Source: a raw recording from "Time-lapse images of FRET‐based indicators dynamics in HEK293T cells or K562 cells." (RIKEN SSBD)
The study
Clustered protocadherins are cell-surface adhesion proteins involved in neuronal self-recognition. The authors test FRET indicators of their binding between cells, comparing original with optimized linkers and matched with mismatched protocadherin pairs.

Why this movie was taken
It is one of several one-minute recordings of the matched pair with optimized linkers. Two live HEK293T populations were mixed and imaged 24 h later: one expresses mouse protocadherin γB2 with the donor mTurquoise2 in EC1, the other γB2 with the acceptor Venus in EC5; both lack the intracellular domain. Top, cyan: donor (405 nm excitation). Bottom, yellow: Venus excited directly at 515 nm, not a FRET channel. Both panels show the same 27.6 x 7.2 µm field, a single confocal plane (60x, Olympus FV1000), 0.046 µm per pixel after 3x enlargement (raw 0.138). 60 frames, about 1.03 s apart, 0 to 60.9 s. Between frames 10 (9.3 s) and 11 (10.4 s), a full-power 515 nm pulse was aimed at a 2.8 µm circle, about 50% from the left and 46% from the top of each panel; it is not drawn. Frames are lightly smoothed, with fixed contrast per channel and no drift or fading correction.

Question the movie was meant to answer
Does donor brightness at the contact change where Venus is targeted for bleaching, as a test for FRET between the two cells' proteins?

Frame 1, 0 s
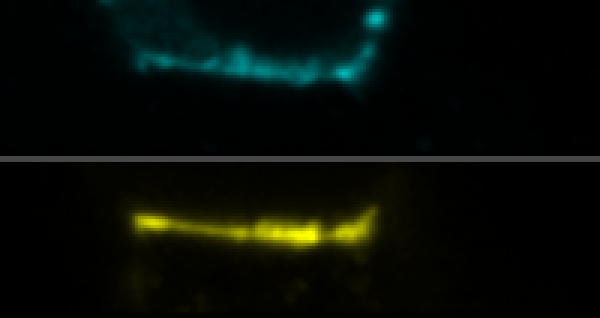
Two HEK293T cells are holding γB2 protocadherin in a shared contact about 11 µm long. The donor cell carries mTurquoise2 on EC1, the outermost domain, and its neighbour carries Venus on EC5, nearer the membrane. Structures of clustered protocadherins show matched molecules binding in trans as antiparallel EC1–EC4 dimers, so EC1 of one partner should lie near EC4–EC5 of the other, perhaps close enough for mTurquoise2 to pass energy to Venus. Both proteins lack the intracellular domain, so adhesion rests on the extracellular domains.

Both proteins are already enriched along the same line, as expected if trans binding traps them there. The interface is patchy, with dense Venus segments separated by thinner stretches, and donor and Venus patches match only partly. Fainter donor signal inside its cell and weak Venus spots in the neighbour are probably protein in the secretory or endocytic pathway. A donor-rich spot beyond one end of the contact has no matching Venus and could be a membrane fold or vesicle.

Overlap at this resolution cannot prove binding. The coming pulse, aimed at the densest Venus segment, tests it: if Venus is quenching mTurquoise2, destroying Venus should brighten the donor locally.

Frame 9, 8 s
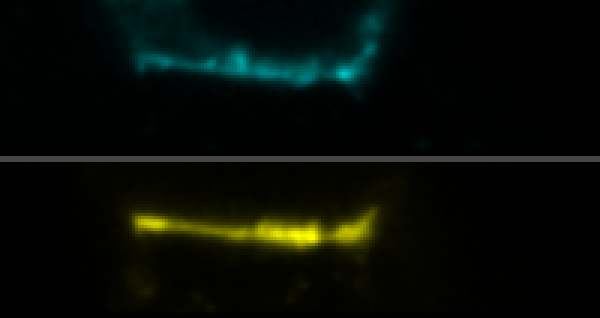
The contact is holding still before the pulse. Over 8 s the dense Venus segments, the thinner stretches between them and the matching donor patches keep their places and nearly their brightness. This suggests that γB2 at the interface is held in a stable array, probably by trans binding together with cis contacts between neighbours on the same membrane, as in other clustered protocadherins. A fixed pattern does not mean that individual molecules are immobile, because exchange within a patch would be invisible here.

The donor-rich spot beyond the contact behaves differently, fading over several seconds to a faint smear while donor at the interface persists. Bleaching alone would not single it out, so it is more likely a vesicle or membrane fold leaving the confocal plane, which fits protein not anchored to a partner. Weak Venus spots inside the neighbour also shift slightly, as trafficking vesicles might.

The steady donor signal at the target gives a usable baseline for judging any rise after the pulse.

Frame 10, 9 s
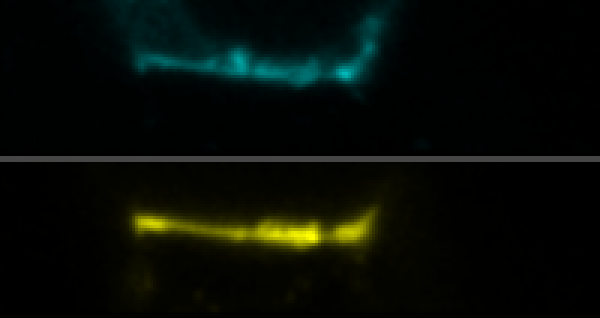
The γB2 contact stays essentially unchanged over this last second before the pulse. The dense Venus segment, its thinner neighbours and the donor along them keep their places, and the small brightness differences are no larger than frame-to-frame flicker. This supports the earlier reading of a stable adhesive array, though one second says little about how fast single molecules exchange.

The donor and Venus patches still match unevenly. The donor cell has a compact donor-rich knob beside the target where Venus is only moderate, probably a membrane fold or local excess of mTurquoise2-γB2 without enough partners. The dense Venus segment has only moderate donor signal, which could mean quenching by Venus or simply fewer donor molecules, and steady images cannot separate these. Contact outside the targeted circle will serve as an internal comparison: quenching predicts a donor rise where Venus is lost, with little change elsewhere.

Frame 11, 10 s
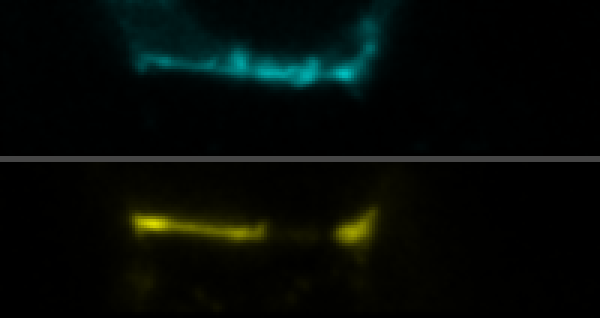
The pulse has destroyed most of the Venus fluorescence in the targeted stretch of contact, and mTurquoise2 facing it brightens in the same interval. Venus falls to about 8% of its earlier level over roughly 3 µm, while donor there rises by nearly 40%, against about 1% flicker before. At the gap's edges, where only about half the Venus or less is lost, donor rises less than 10%, and donor farther away, including the knob and the spot on either side, changes by only a few per cent. This graded, local rise is what loss of quenching by Venus predicts. Because the two fluorophores sit on different cells, it supports EC1 of one γB2 lying within nanometres of EC5 on its partner, as in an antiparallel trans dimer.

The membrane itself has not parted, since donor still spans the gap. The gap's clear edges suggest little Venus-γB2 has moved in so far, fitting a stable array.

A focus shift should have changed donor along the whole contact, so it is unlikely to explain the rise. Venus photoconverted to a cyan-emitting form could still contribute. In other work on fixed cells, strong light at the yellow protein's wavelength also brightened cyan proteins by 5–15% (PMC3072413), less than the rise here. The mismatched pair would help test both.

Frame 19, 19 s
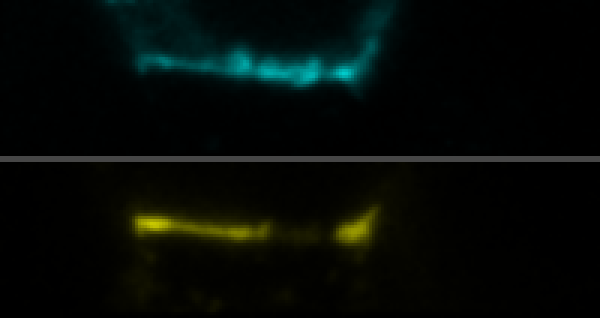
The γB2 contact keeps its bleached gap almost unfilled for the 9 s after the pulse, so very little fluorescent Venus-γB2 is moving in from either side. Venus within the gap creeps from about 8% to 11% of its earlier level, mostly in the first 5 s. That could be a small mobile fraction or Venus molecules recovering from a reversible dark state. The intact segments flanking it stay dense up to their edges. Membrane proteins diffusing freely, at typical rates of 0.1 µm²/s or more, would have blurred a 3 µm gap considerably by now. With no intracellular domain to tether it, γB2 is probably held by trans binding and cis contacts; the related γB4 lacking this domain packs into ordered zigzag arrays between HEK293 cells (PMC11830823).

mTurquoise2 opposite the gap stays bright, as expected if its partners remain in place but can no longer accept energy. This persistence argues against a brief focus flicker, but not against photoconverted Venus.

Donor along the free side membrane is more changeable: a bead beyond the contact's end smooths away, and the knob becomes slightly rounder, probably through local membrane movement.

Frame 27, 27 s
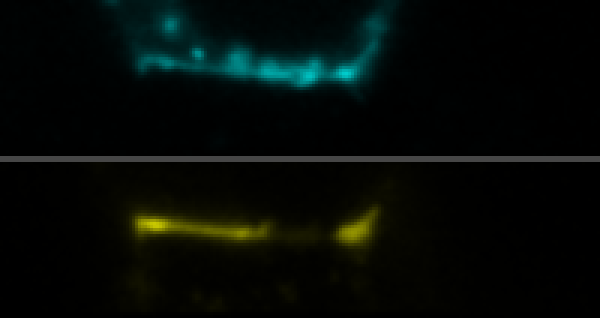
Donor-cell vesicles are moving through the cytoplasm while the γB2 contact stays locked. A compact mTurquoise2 spot appears within one frame at 23 s, about half a micrometre inside the donor cell from the unbleached contact. It then jitters by only 0.1–0.2 µm, and a larger spot deeper in the cell emerges at 26–27 s. Such sudden arrivals probably mean that γB2-carrying vesicles or endosomes are entering the thin confocal plane. Neither spot is seen to bud from or fuse with the membrane, so delivery and uptake cannot be told apart. Neither has matching Venus, which gives no sign of partner protein being pulled across, although Venus dims in acidic endosomes more than mTurquoise2 does.

The knob loses some donor signal and looks more diffuse, probably from a membrane fold relaxing or leaving focus. In the bleached gap, Venus remains a trace 17 s after the pulse, while the donor opposite stays bright. That strengthens the case for slow γB2 exchange and a lasting loss of quenching.

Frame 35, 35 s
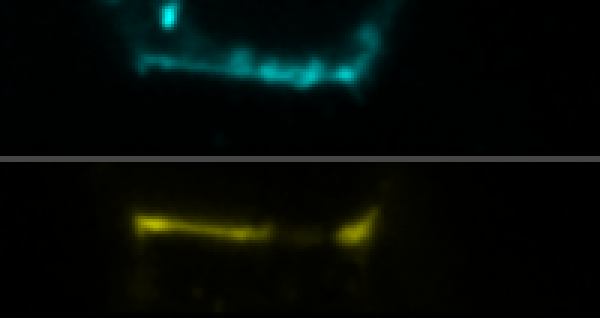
Donor-cell vesicles keep moving while the γB2 contact stays fixed. The deeper mTurquoise2 structure brightens sharply from 28 to 30 s, becomes the brightest donor feature in the field, then elongates as it drifts about 0.3 µm away from the contact. A gain this fast is probably a cargo-rich endosome or secretory carrier rising fully into the confocal plane, or several merging, rather than new protein. Its lack of matching Venus could also contribute to its brightness, since donor there is probably unquenched.

The small spot near the membrane holds its place until 33 s, shifts about 0.3 µm inward and blurs at 34 s, and is gone by 35 s. Its inward departure, with no brightening of the membrane beside it, favours leaving the plane over fusing with the contact.

Free membrane beyond the contact's end bulges again, but the bleached gap still holds only a trace of Venus 25 s after the pulse and its donor stays bright. γB2 therefore remains far less mobile at the contact than in these compartments.

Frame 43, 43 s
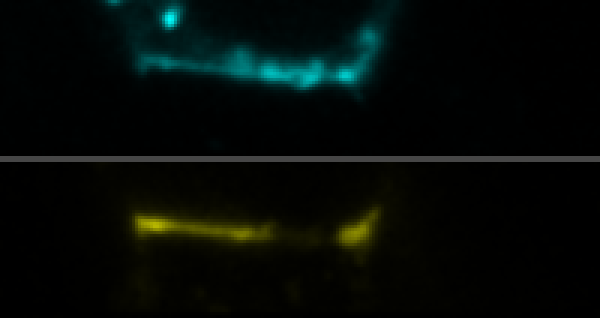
The large donor-cell vesicle leaves view and probably returns, while the γB2 contact stays locked. Its mTurquoise2 signal is strong until 37 s, drops sharply by 38 s, and is a broad, dim remnant at 39–40 s that lies about 0.3 µm farther from the contact, at the edge of the field. It recovers by 43 s as a compact, rounder spot within about 0.2 µm of its earlier position. Reappearance so close by suggests one tethered endosome or carrier that dipped out of the confocal plane and perhaps slipped partly beyond the field, though a second vesicle could have replaced it. Donor at the contact holds steady throughout, ruling out a focus shift of the whole field.

A very faint, nearly stationary spot in the Venus cell's donor channel coincides with a weak Venus spot. Venus bleed-through is unlikely, because other Venus spots of similar brightness carry no donor signal. The spot could be γB2 taken across from the donor cell together with its partner, or an autofluorescent lysosome.

The bleached gap still holds only a trace of Venus 33 s after the pulse, and its donor remains bright. This extends the evidence for very slow lateral γB2 exchange and lasting loss of quenching.

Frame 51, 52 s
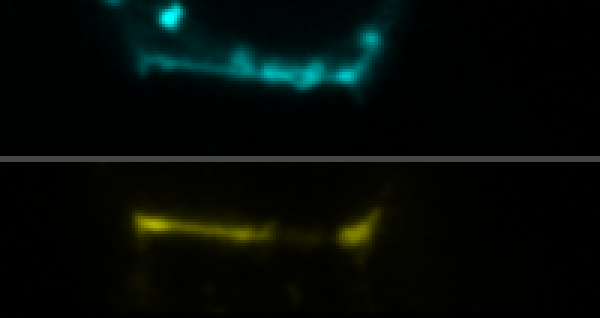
The donor cell's large vesicle comes fully back into the confocal plane, about as bright as before, while the γB2 contact stays locked. Its mTurquoise2 signal grows from a compact spot at 43 s to a wider, elongated body by 47 s, then holds and looks slightly lobed at 52 s, all within about 0.2 µm of its earlier position. This fits the tethered endosome or carrier proposed earlier, but the lobed outline could also mean two vesicles lying together or a tubule; fusion is not resolved. A donor bead on the free membrane beyond the contact's end sharpens and brightens at 45 s, weakens, and brightens again around 51 s, probably a small fold or vesicle tightening or moving through focus.

The bleached gap holds only a trace of Venus 42 s after the pulse, with its flanking edges still sharp. Most γB2 there is therefore either immobile or diffusing far more slowly than a free membrane protein. Donor opposite the gap keeps its brightness, so the loss of quenching persists.

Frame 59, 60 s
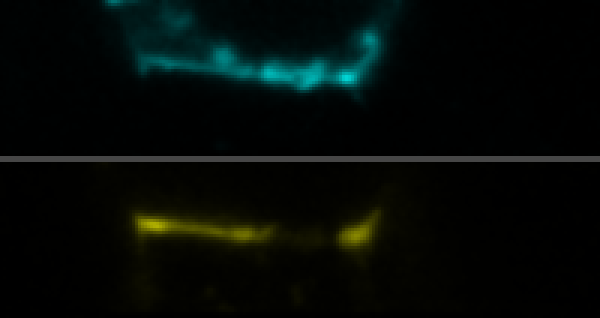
The donor cell's knob slides along the γB2 contact, away from the bleached gap, while the contact itself stays locked. The knob holds still until 57 s, then moves about 0.7 µm in roughly 3 s and rounds up, leaving only thin mTurquoise2 signal where it sat. My earlier reading as a membrane fold now looks less likely: a vesicle lying against the membrane fits better, perhaps moved by a motor. Release of a bud remains possible, since no neck or scission is resolved.

The large vesicle changes shape before it fades. A small bright body juts from it at 53 s and is gone a second later, and a short arm shows on another side at 56 s. This favours a cluster of vesicles or a tubulating endosome over a single round one. From 57 s it spreads into a dim, broad remnant, leaving the plane or dispersing, as donor at the contact holds steady.

About 50 s after the pulse, Venus in the gap is still a trace and the donor opposite stays bright. The movie thus supports FRET between γB2 on the two cells and very slow lateral exchange; photoconverted Venus still needs excluding with the mismatched pair.

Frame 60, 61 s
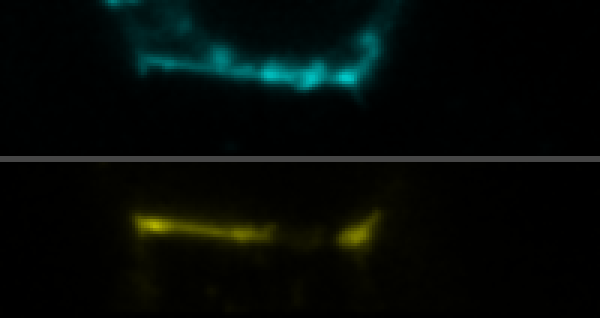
The γB2 contact does not change visibly in this last second. The Venus gap stays a bare trace with both flanks dense, and mTurquoise2 opposite it stays bright, with differences no larger than frame-to-frame flicker. The donor cell's knob is still sliding but slowing: it shifts a further 0.1 µm or so, about half its first step near 57 s, and keeps its rounded shape beside the unbleached contact. A vesicle being carried along the membrane could slow like this, and so could a membrane bud; the recording ends before it shows whether the knob stops.

Over the 50 s since the pulse, the paired loss of Venus and gain of donor has stayed together on the same stretch of contact while nearby vesicles moved freely. That fits γB2 from the two cells staying closely apposed in a slowly exchanging array. Individual bonds could still open and re-form within it, because the movie follows patches of many molecules, not single pairs.

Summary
Two HEK293T cells adhere through γB2 on both surfaces, most likely as antiparallel trans dimers, as clustered protocadherin structures show (PMC5106212). Such dimers would bring mTurquoise2 on EC1 near the partner's Venus on EC5. From 0 to 9 s, both proteins stayed enriched in steady patches along an 11 µm contact. The pulse (by 10.4 s) left about 8% of Venus over about 3 µm, and mTurquoise2 facing that stretch brightened by nearly 40% within the same frame interval. Donor still spanned the gap, so the membranes did not part. Venus in the gap crept to about 11% within some 5 s and then stopped rising, while its donor stayed bright to 61 s, so little fluorescent γB2 moved in, probably because trans and cis contacts hold it. The donor cell remained active nearby: a small spot appeared at 23 s and was gone by 35 s, a large vesicle brightened and faded repeatedly from 26 s, and a knob beside the contact moved about 0.8 µm after 57 s.

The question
Yes, donor at the targeted contact brightens when Venus is destroyed. The rise is nearly 40% between 9.3 and 10.4 s, while donor on unbleached contact changes by only a few per cent, and it persists to 61 s. Read as FRET, it means an apparent efficiency near 28%. Three other recordings of this matched pair with optimized linkers rise by 25–49%; two with the original linkers rise by only 14–19% after similar Venus loss. Since Venus and pulse are alike, photoconverted Venus or pulse-brightened donor is unlikely to explain most of the rise, although donor-to-Venus ratios may differ between cells. A focus shift is unlikely because the flanking donor held steady. Unbleached contact brightens slowly by about 10% later, perhaps because imaging bleaches 20–35% of its Venus and relieves quenching there too. Mismatched pairs, not examined here, remain the decisive control.

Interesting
First, γB2 exchanges very slowly without its intracellular domain. The gap's edges fit most γB2 diffusing slower than about 0.005 µm²/s. E-cadherin without its tail is not slowed by its extracellular contacts (PMC4728362), whereas tailless γB4 packs into ordered zigzag arrays (PMC11830823), so γB2 may be held in a similar lattice. I am fairly sure of slow exchange, less sure of the cause. Recovery could be followed for many minutes, comparing cis-interface mutants with γB2 on free membrane.

Second, the contact is not perfectly fixed. Between 10 and 61 s, Venus beside the gap and the donor patches facing it shift about 0.2 µm the same way, while the end farthest from the gap moves only about 0.1 µm. The two γB2 layers may be mechanically coupled as the contact stretches. I am moderately sure of the shift, but cell movement could carry both. Tracking patches on both cells while perturbing actomyosin would test coupling.

Third, the donor-rich knob moves along the contact, suggesting a γB2 vesicle in transport or a detaching bud. I am sure it moved, unsure what it is. Endosome markers, surface-only labelling and microtubule depolymerisation would distinguish these.

